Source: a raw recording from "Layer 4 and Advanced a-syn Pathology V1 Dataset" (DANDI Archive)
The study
Alpha-synuclein preformed fibrils, which seed Lewy-like aggregates, were injected into mouse primary visual cortex (V1), and neuronal calcium was imaged there in vivo: in layer 4 (another mouse line, 3-6 months after injection) and at an advanced stage (Thy1-jRGECO1a mice, 11-13 months).

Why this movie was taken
It is one of many runs, with or without visual stimulation, collected to follow V1 activity. This is a spontaneous activity run in live Thy1-jRGECO1a mouse 1127, 13 months after injection; the file does not say whether it got fibrils or was a control. Two-photon imaging of jRGECO1a, a red calcium indicator in excitatory neurons, shown in grey; it brightens when they fire and does not label aggregates. Left: fluorescence. Right: same field, rise above each pixel's 30th percentile in this clip, 0% (black) to +40% (white); fine speckle is noise, embossed edges are tissue motion. The clip is 59.6 s of a longer run, 150 frames 0.4 s apart, each averaging 4 raw frames (10 Hz), so fast events are blurred. Frames were rigidly aligned and smoothed in time and space. Scale and depth not given; orientation may be rotated or mirrored. Not chosen for content; may be uneventful.

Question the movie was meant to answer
What calcium activity, if any, occurs in V1 excitatory neurons during a spontaneous run, where and when?

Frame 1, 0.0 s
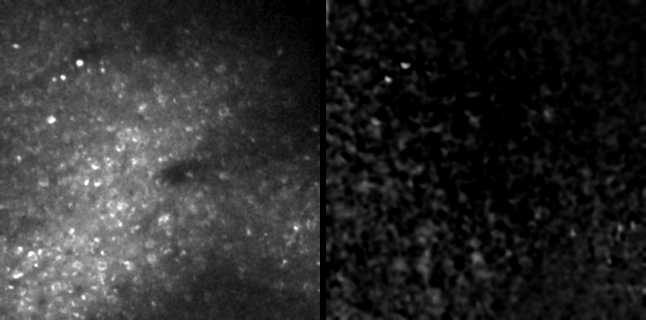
The excitatory neurons of this mouse's visual cortex sit in a dense mesh of dendrites and axons, and the jRGECO1a they carry reports their firing. Spikes open voltage-gated calcium channels, calcium enters, and the indicator brightens, then fades over some hundreds of milliseconds as calcium is cleared. Many cell bodies appear as small rings because the indicator mostly stays out of the nucleus. The diffuse glow between them is neuropil, and the dark elongated gap near the middle is probably a blood vessel. A few compact, very bright bodies could be indicator-filled cells or, as reported for jRGECO1a in other work, indicator trapped in lysosomes; brightness alone does not mean firing.

With no visual stimulus, any activity must come from ongoing cortical drive, such as recurrent input and arousal state. The run asks which cells fire, and whether alone or together. Whether this mouse carries seeded alpha-synuclein pathology is unknown.

The network starts near its quiet baseline: most cells and neuropil show only faint, patchy rises. The two strongest signals lie on the lower edges of two of the very bright bodies and are half-moon shaped, so slight tissue displacement explains them better than calcium entry. No cell is convincingly active yet.

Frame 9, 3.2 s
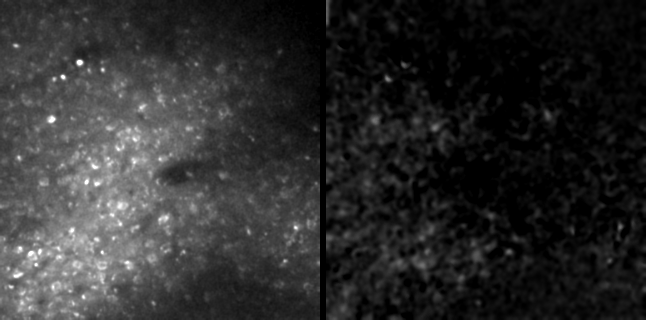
The network stays close to its quiet baseline, with no cell body showing the abrupt rise and slower fade expected from a burst of spikes. The half-moon signals on the very bright bodies weaken, return between about 1.2 and 2.0 s, then fade again, while slanted, embossed edges appear across neighbouring tissue. Such shared timing supports the earlier reading of tissue displacement rather than firing. Each displacement lasts a second or more, so a small body movement is a better guess than single breaths, which would largely blur out here.

By 2.8 to 3.2 s the embossing has eased, and the cell-dense region carries a faint, diffuse haze spanning cell bodies and neuropil. Weak, shared synaptic and dendritic activity could produce this, but so could a slight focus shift, and the rise is barely above the flicker. One ring-shaped cell beyond the vessel, toward the dimmer tissue, stays slightly raised throughout; it may hold residual calcium from low-rate firing, though without a clear onset this remains a guess.

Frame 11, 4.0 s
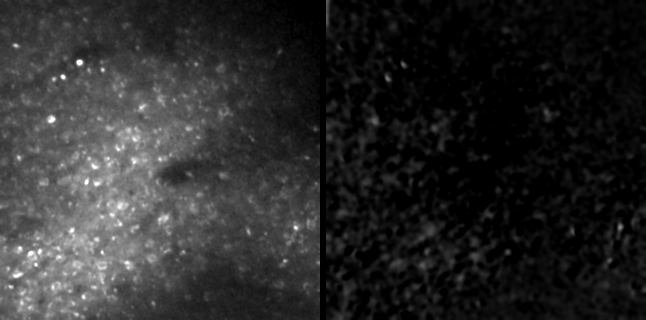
The network slips back toward baseline, and no cell body fires a recognisable burst. The faint haze over the cell-dense region thins between 3.2 and 4.0 s, in cell bodies and neuropil together, leaving scattered patches. A weak, shared calcium signal clearing from dendrites and axons after input subsides could fade over this time, but so could tissue settling back into focus. The change is too small, and too uniform across cells, to choose between them.

A few small spots in the cell-dense region outlast the haze, dimming gradually or holding steady. They could be individual neurons with slightly raised calcium, but none shows an onset. The ring-shaped cell beyond the vessel also weakens by 4.0 s, which fits slow calcium clearance but does not prove earlier firing. Narrow signals persist beside bright bodies, including at the far side beyond the vessel, and are more likely residual displacement than activity.

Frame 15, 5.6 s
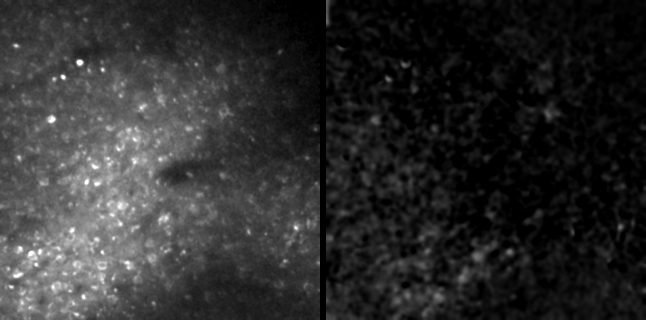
The network begins a weak, shared rise, the clearest candidate for spontaneous activity so far. Cell bodies and neuropil stay near baseline to 4.8 s, with slanted motion edges at 4.4 s. A haze then spreads through the cell-dense region at 5.2 s and strengthens by 5.6 s. It is strongest along the border with the dim tissue below, where several cell-sized patches brighten over successive frames.

Shared cortical input, perhaps from an arousal fluctuation, could raise calcium across many dendrites and axons while driving a few neurons to spike. The smooth build-up and uneven strength fit this better than sideways motion, but the half-moons on the very bright bodies also return at 5.2 s, so a focus shift remains possible.

The ring-shaped cell beyond the vessel strengthens again. Its recovery weakens the idea of simple calcium clearance; renewed low-rate firing or slight displacement would both fit.

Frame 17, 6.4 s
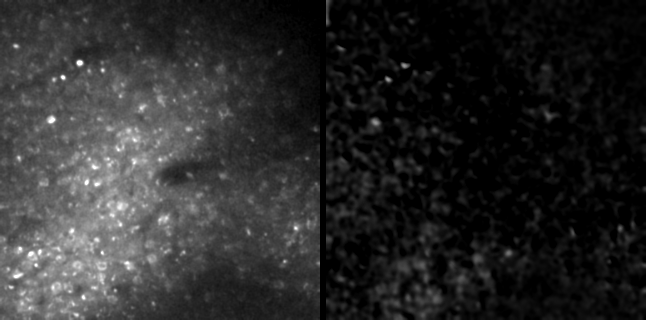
The weak shared rise subsides, so the network drifts back toward baseline without any neuron showing a clear burst. From 5.6 to 6.0 s the haze over cell bodies and neuropil thins only slightly, and the cell-sized patches along the border with the dim tissue dim together. This gradual first step fits calcium being cleared as shared input wanes.

The larger loss by 6.4 s is harder to read, because the half-moons on the very bright bodies sharpen and slanted edges reappear, so displaced tissue probably contributes. Haze and half-moons now change in opposite directions, which weakens a single focus shift as the cause of both, though a different movement could still do this.

A group of cell-sized patches near the lower border stays modestly raised, possibly neurons with lingering calcium. The ring-shaped cell beyond the vessel shrinks to a narrow residue, leaving its firing unproven.

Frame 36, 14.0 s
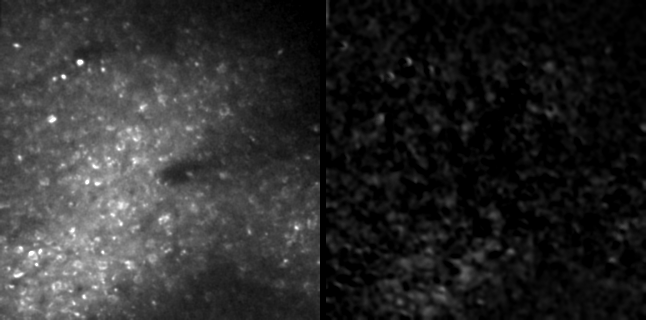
The network produces another weak, shared rise, strongest around 9.2 to 9.6 s, without any neuron firing a clear burst. From a low point near 7.6 s, fluorescence climbs by about 3% in cell bodies and neuropil of the cell-dense region alike, then falls back by 10.4 s, so this swell is about as strong as the one at 5.6 s. The half-moons hardly change during the climb and strengthen, with slanted edges, only as it fades. That timing favours shared input over sideways movement, although a small focus shift remains possible.

A weaker rise around 12.4 to 13.2 s is less trustworthy, because the tissue is moving sideways then and the half-moons have changed sides by 14.0 s.

The tissue along the lower border stays modestly raised almost throughout. jRGECO1a signals normally fade within about a second after firing stops, so the lingering calcium I suggested at 6.4 s is unlikely; sustained low-rate activity or a slow shift in focus or tilt fits better. The haze's repeated return also makes the 5.6 s rise less distinctive as a single event. The ring-shaped cell beyond the vessel only flickers.

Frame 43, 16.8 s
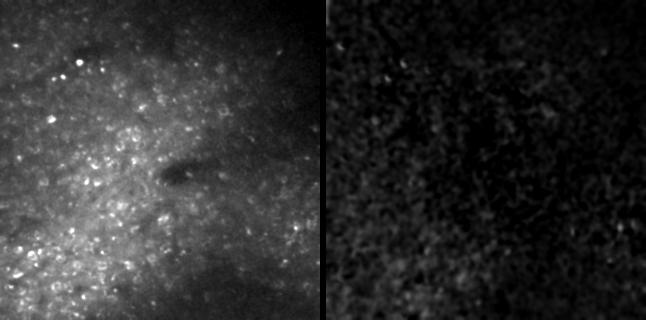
The network again shows a weak, shared rise rather than separate neurons firing. Cell bodies and neuropil in the cell-dense region stay near baseline to 16.0 s, then a faint haze appears at 16.4 s and spreads more evenly by 16.8 s, sparing the tissue around the vessel. Weak common input calcium in many dendrites and axons could do this, and no cell body stands out as bursting.

Movement remains a strong rival. The half-moons on the very bright bodies persist through 16.0 s, weaken at 16.4 s, and by 16.8 s sit on roughly the opposite sides, so the tissue shifts as the haze builds. Small signals beside bright cells at the far side beyond the vessel strengthen then too, and probably share that cause.

The raised patches along the lower border are clearest around 14.4 s, then soften and merge into the haze. Several have dark notches beside them, which favours slow displacement over the sustained firing considered earlier.

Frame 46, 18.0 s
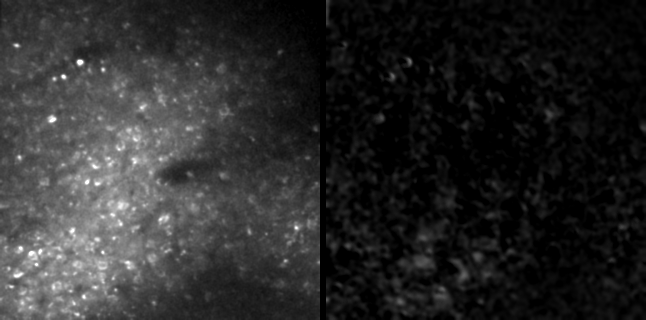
The weak shared rise ends, and the network returns toward baseline without any neuron firing a recognisable burst. The haze over the cell-dense region holds to 17.2 s, thins at 17.6 s and has largely gone by 18.0 s except near the lower border. A fade over roughly 0.8 s in cell bodies and neuropil together is about what jRGECO1a would show if shared input stopped and calcium was cleared. Tissue drifting back into focus would look similar, and the half-moons on the very bright bodies sharpen into arcs by 18.0 s, so movement continues.

Along the lower border, a few patches do the opposite: as the haze clears, they stand out more, and one broad patch strengthens steadily from 17.2 to 18.0 s. A small group of neurons or their dendrites could be gaining calcium locally, but a neighbouring patch is crescent-shaped, like the displaced bright bodies. Slow local displacement or a focus change therefore remains the safer reading.

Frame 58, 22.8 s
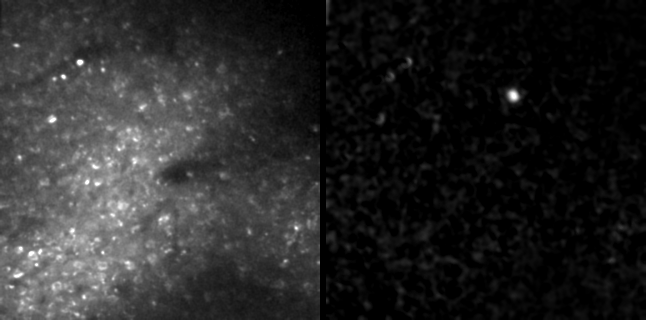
One neuron becomes strongly active, giving the run its first convincing cell-specific calcium event. At the upper side of the cell-dense region, beyond the vessel and near the dim tissue, a compact, body-sized spot starts to brighten at 19.6 s, is bright by 20.4 s and is still bright at 22.8 s. Its direct fluorescence rises by about 45% in roughly a second, then holds level. Neighbouring cells keep their outlines and brightness across this onset. The larger tissue shift near 13 s changed the same place by less than a tenth, so neither sideways motion nor a change of depth explains the event.

In other Thy1-jRGECO1a mice the signal halves within about 0.2 s after a response [PMC6181368], so one spike would be long gone. The cell is probably firing repeatedly, with calcium entry keeping pace with clearance. Unusual calcium handling after an intense burst is also possible, since the direct fluorescence, which is not saturated, shows no separate bursts.

The surrounding network stays quiet, so this is not a shared event. The lower-border patches weaken, partly return at 19.6 to 20.0 s and mostly fade by 22.8 s, without any clear link to this neuron.

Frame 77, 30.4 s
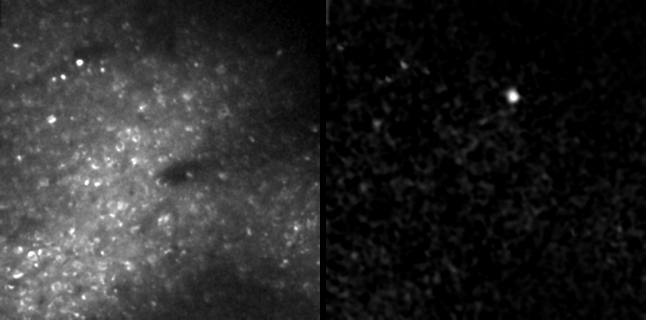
The single active neuron stays strongly raised through 30.4 s, about ten seconds after it became bright, with no decline and no spread to neighbouring cell bodies. One burst would normally have faded severalfold sooner, which weakens the slow clearance I allowed at 22.8 s. Its direct fluorescence, which is not saturated, keeps within about 3% of a level plateau, so there are no separate bursts that these 0.4 s frames can resolve. Tonic firing, with calcium entry balancing extrusion, is one reading. Failed calcium handling in a stressed or ageing cell could also hold calcium high without spikes. Calcium fluorescence alone cannot separate the two, and neither implies synuclein pathology here.

From 28.0 s, faint streaks lie beside this neuron, toward the cell-dense region. They could be one of its dendrites gaining calcium, but they change shape and barely exceed the speckle.

The surrounding network remains near baseline. Its haze is minimal at 24.0 s, returns weakly along the lower border around 25.2 to 26.4 s and is slightly broader at 29.2 s, without any second cell clearly firing.

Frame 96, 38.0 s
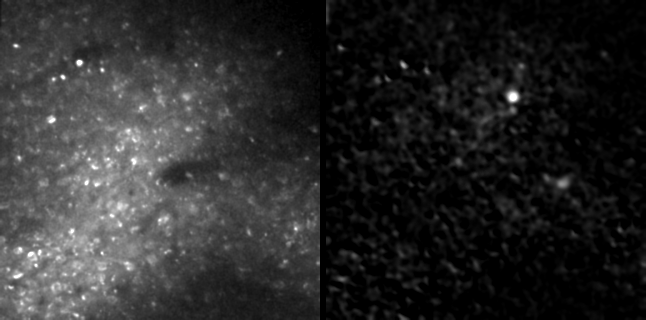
The active neuron remains strongly raised through 38.0 s, about 18 s after it became bright, and a probable dendrite beside it now stands out. A thin, curved process emerges by 31.6 s, runs clearly into the cell-dense region at 32.8 s, and keeps roughly the same path through 38.0 s while becoming broader and patchier. Its link to this cell strengthens the dendrite reading I held back at 30.4 s, but its timing is odd. Back-propagating spikes reach dendrites within milliseconds, and in V1 layer 5 neurons dendritic and somatic calcium events are strongly coupled [PMC6974354], whereas this process brightens gradually about ten seconds after the cell body. Slow tissue drift bringing it into focus, or calcium spreading slowly through an overloaded cell, fits that lag better than ordinary firing. A small spot beside the cell has brightened steadily since before the neuron's onset, which favours drift.

From 37.2 s a second, weaker cell-sized patch brightens just beyond the end of the vessel, where only a faint trace lay at 36.8 s, and by 38.0 s it is clear. Its surroundings change little and the tissue is moving only slowly, so this is probably another neuron firing, though slight movement is not excluded.

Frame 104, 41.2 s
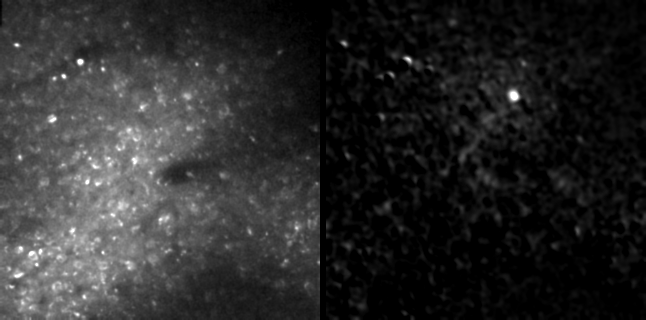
The active neuron keeps its high calcium through 41.2 s, about 21 s after it brightened, with no decline and no clear recruitment of neighbours. Its fluorescence steps up by about a tenth between 40.4 and 41.2 s, but the tissue shifts abruptly at the same moment and the half-moons change sides, so better focus explains the step more simply than extra calcium. Its probable dendrite is patchy at 38.4 s, blurs into a streaky haze from 39.2 to 40.0 s, then appears by 40.8 s as a longer, straighter process into the cell-dense region, ending at about the same distance and direction from the cell body as before. That shared course supports one dendrite; movement probably brings different stretches into focus, so the changing outline need not mean calcium is spreading along it.

The second, weaker patch beyond the vessel peaks at 38.4 s, falls to about two-thirds of its peak rise by 39.2 s, holds there until about 40.8 s and is still partly raised at 41.2 s. A burst followed by continued lower-rate firing would fit, because jRGECO1a clears too quickly for one brief burst to last this long. The peak precedes the abrupt shift, which makes firing the better reading, though the later fall overlaps movement. Elsewhere the network stays near baseline.

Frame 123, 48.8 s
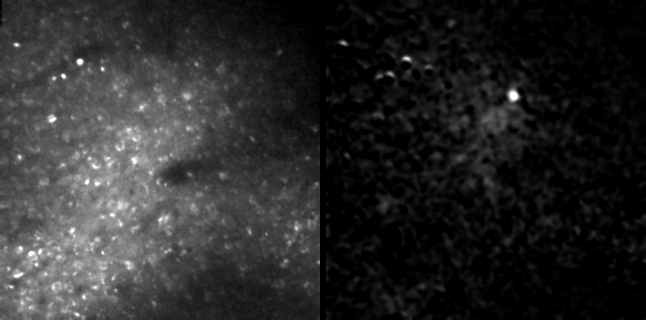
The active neuron holds its high calcium through 48.8 s, about 28 s after it brightened, and the raised signal around it now looks like more than one dendrite. The straight process into the cell-dense region is clear at 42.4 s and again from 44.8 to 46.4 s. At 44.8 s the half-moons on the very bright bodies weaken to about half, so the tissue moves partway back, yet the process persists; sideways displacement alone is a poor explanation for it, though a lasting depth offset is not excluded.

The tissue around the neuron also carries a haze that is strongest at about 42 to 43 s, eases until 47.6 to 48.0 s, and begins to recover by 48.8 s, when it is densest on the cell-dense side. At 46.4 s a second faint arm seems to leave the cell body. Branches just outside the focal plane could produce both, so the single dendrite I favoured at 41.2 s may be too simple. Local neuropil activity is also possible, but this slow waxing and waning over several seconds does not look like discrete bursts of input.

The weaker patch beyond the vessel does not return, and no other cell body convincingly fires.

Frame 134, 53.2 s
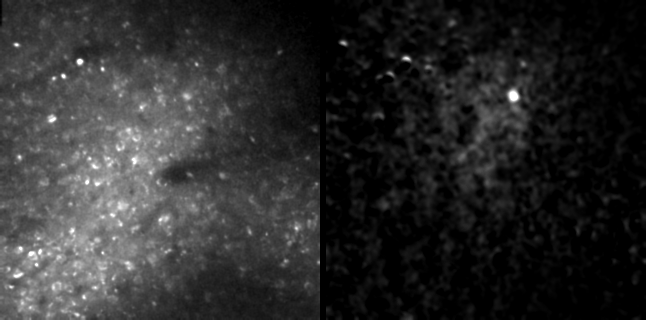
The active neuron stays strongly raised through 53.2 s, about 33 s after it brightened, with no decline and no clear recruitment of another cell body. Tonic firing or failed calcium handling would both fit; the direct fluorescence is not saturated and stays level, so neither separate bursts nor a slow decay is being hidden.

The haze on its cell-dense side strengthens by roughly two-thirds from 48.8 to 53.2 s and spreads slightly, while the half-moons on the very bright bodies keep the same orientation. Such a steady offset suggests that a different depth is in focus, so blurred dendrites of this neuron remain a good explanation, though weak activity in the surrounding neuropil would look similar. A ring within the haze, clearest at 52.0 to 52.4 s, is much wider than the active cell body and has lost its shape by 53.2 s, so it is not evidence of a second neuron firing.

A small spot on the neuron's opposite side, toward the dim tissue, strengthens from 51.2 s, and a faint thread seems to link them until 51.6 s. The spot sits on the edge of a compact bright body that was there before the neuron became active, so displacement explains it better than a newly active process.

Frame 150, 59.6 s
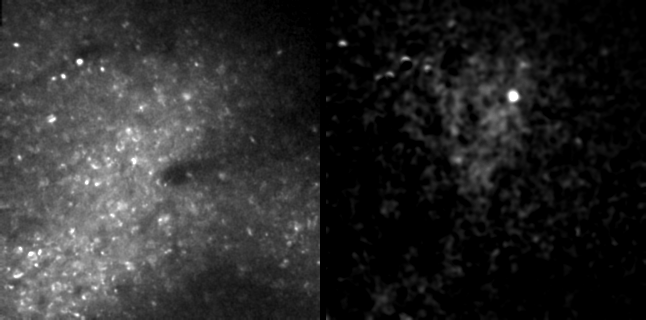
The active neuron stays strongly raised to the end of the clip, about 39 s after it brightened. Its direct fluorescence is not saturated and shows no decline, so a hidden slow decay is ruled out, but tonic firing and failed calcium handling remain unresolved.

The haze on its cell-dense side briefly condenses at 55.2 s into a patch wider than the cell body, softens by 56.4 s, and broadens toward the vessel and the very bright bodies by 59.6 s. A short burst of local neuropil input could do this, but the patch has no clear cell outline. This spread makes the blurred dendrites I favoured at 53.2 s too narrow an explanation for the whole haze. The half-moons keep their orientation, and tissue along the lower border is now dimmer than it was earlier while the neuron's surroundings are brighter, so a slow depth or tilt change probably contributes, alongside any weak shared activity.

A small spot farther into the haze recurs in one place without a clear onset. Overall, this run shows one convincing, persistently raised neuron and one weaker, briefer candidate near the vessel in an otherwise quiet network, with no strong synchronous event.

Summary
V1 excitatory neurons carry jRGECO1a, which brightens when spikes let calcium in and fades as it is cleared. From 0 to 18 s the network stayed near baseline, with weak swells of about 1 to 3% over cell bodies and neuropil peaking near 3.2, 5.6, 9.2 and 16.8 s. Tissue motion accompanied some of them, but hardly changed during the 9.2 s climb. Between 19.6 and 20.4 s one compact, body-sized spot beyond the vessel brightened by about 45%, and it stayed bright to 59.6 s without decline or recruiting neighbours. A process toward the cell-dense region appeared gradually from about 28 to 32 s. Haze around the neuron grew from about 37 s, eased near 47.6 s, and grew again to the end. A second, weaker patch near the vessel's end rose at 37.2 to 38.4 s and faded by about 42.4 s.

A depth shift does not explain the spot's onset: neighbouring cells kept their outlines and brightness as it appeared, and the real tissue shifts near 13 and 40 s changed it by only about a tenth. Slow drift did occur, shown by a small nearby spot that brightened across the whole clip, and it probably shaped the later haze and process.

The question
The movie answers this partly. One neuron shows a clear calcium rise at 19.6 to 20.4 s and then a 39 s plateau; the direct fluorescence is not saturated, so the lack of decline is real. Whether that plateau means spikes cannot be told from calcium alone. A second cell-sized patch probably fired from 37.2 s, with a rise, a peak at 38.4 s and a fade over about four seconds. No strong synchronous event occurs. In a run of what looks like the same field two months earlier, labelled drifting gratings, cells and neuropil rose together by 10 to 25%, so an event of that size would have been visible here. The 1 to 3% swells could be weak shared activity or small focus changes. Averaging and noise could still hide brief or sparse firing.

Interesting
1. The neuron's signal plateaus for about 39 s, although in other Thy1-jRGECO1a mice it halves within about 0.2 s after a response [PMC6181368]. This could mean tonic firing or calcium overload in a stressed cell; I cannot rank them. Calcium overload has been linked to neuronal injury in brain slices [PMC11232372], but nothing here shows that this cell is dying or holds an aggregate. Targeted electrical recording and re-imaging the cell later would separate them.

2. A process seems to run from this cell into the cell-dense region (32.8, 41.2 s), but it brightens about ten seconds after the cell body. Spikes would reach a dendrite almost at once, so slow drift into focus, or calcium spreading slowly, is more likely; confidence is moderate. Tracing it in a z-stack, and testing whether its signal follows the cell body's, would help.

3. Haze favours the lower border early (6.4, 18.0 s) and tissue around the neuron late (59.6 s). This could be a change in local neuropil drive, but the two regions drift slowly in opposite directions, so tilt or depth change is more likely; confidence is moderate. A calcium-insensitive reference channel, with pupil and locomotion recording, would distinguish them.

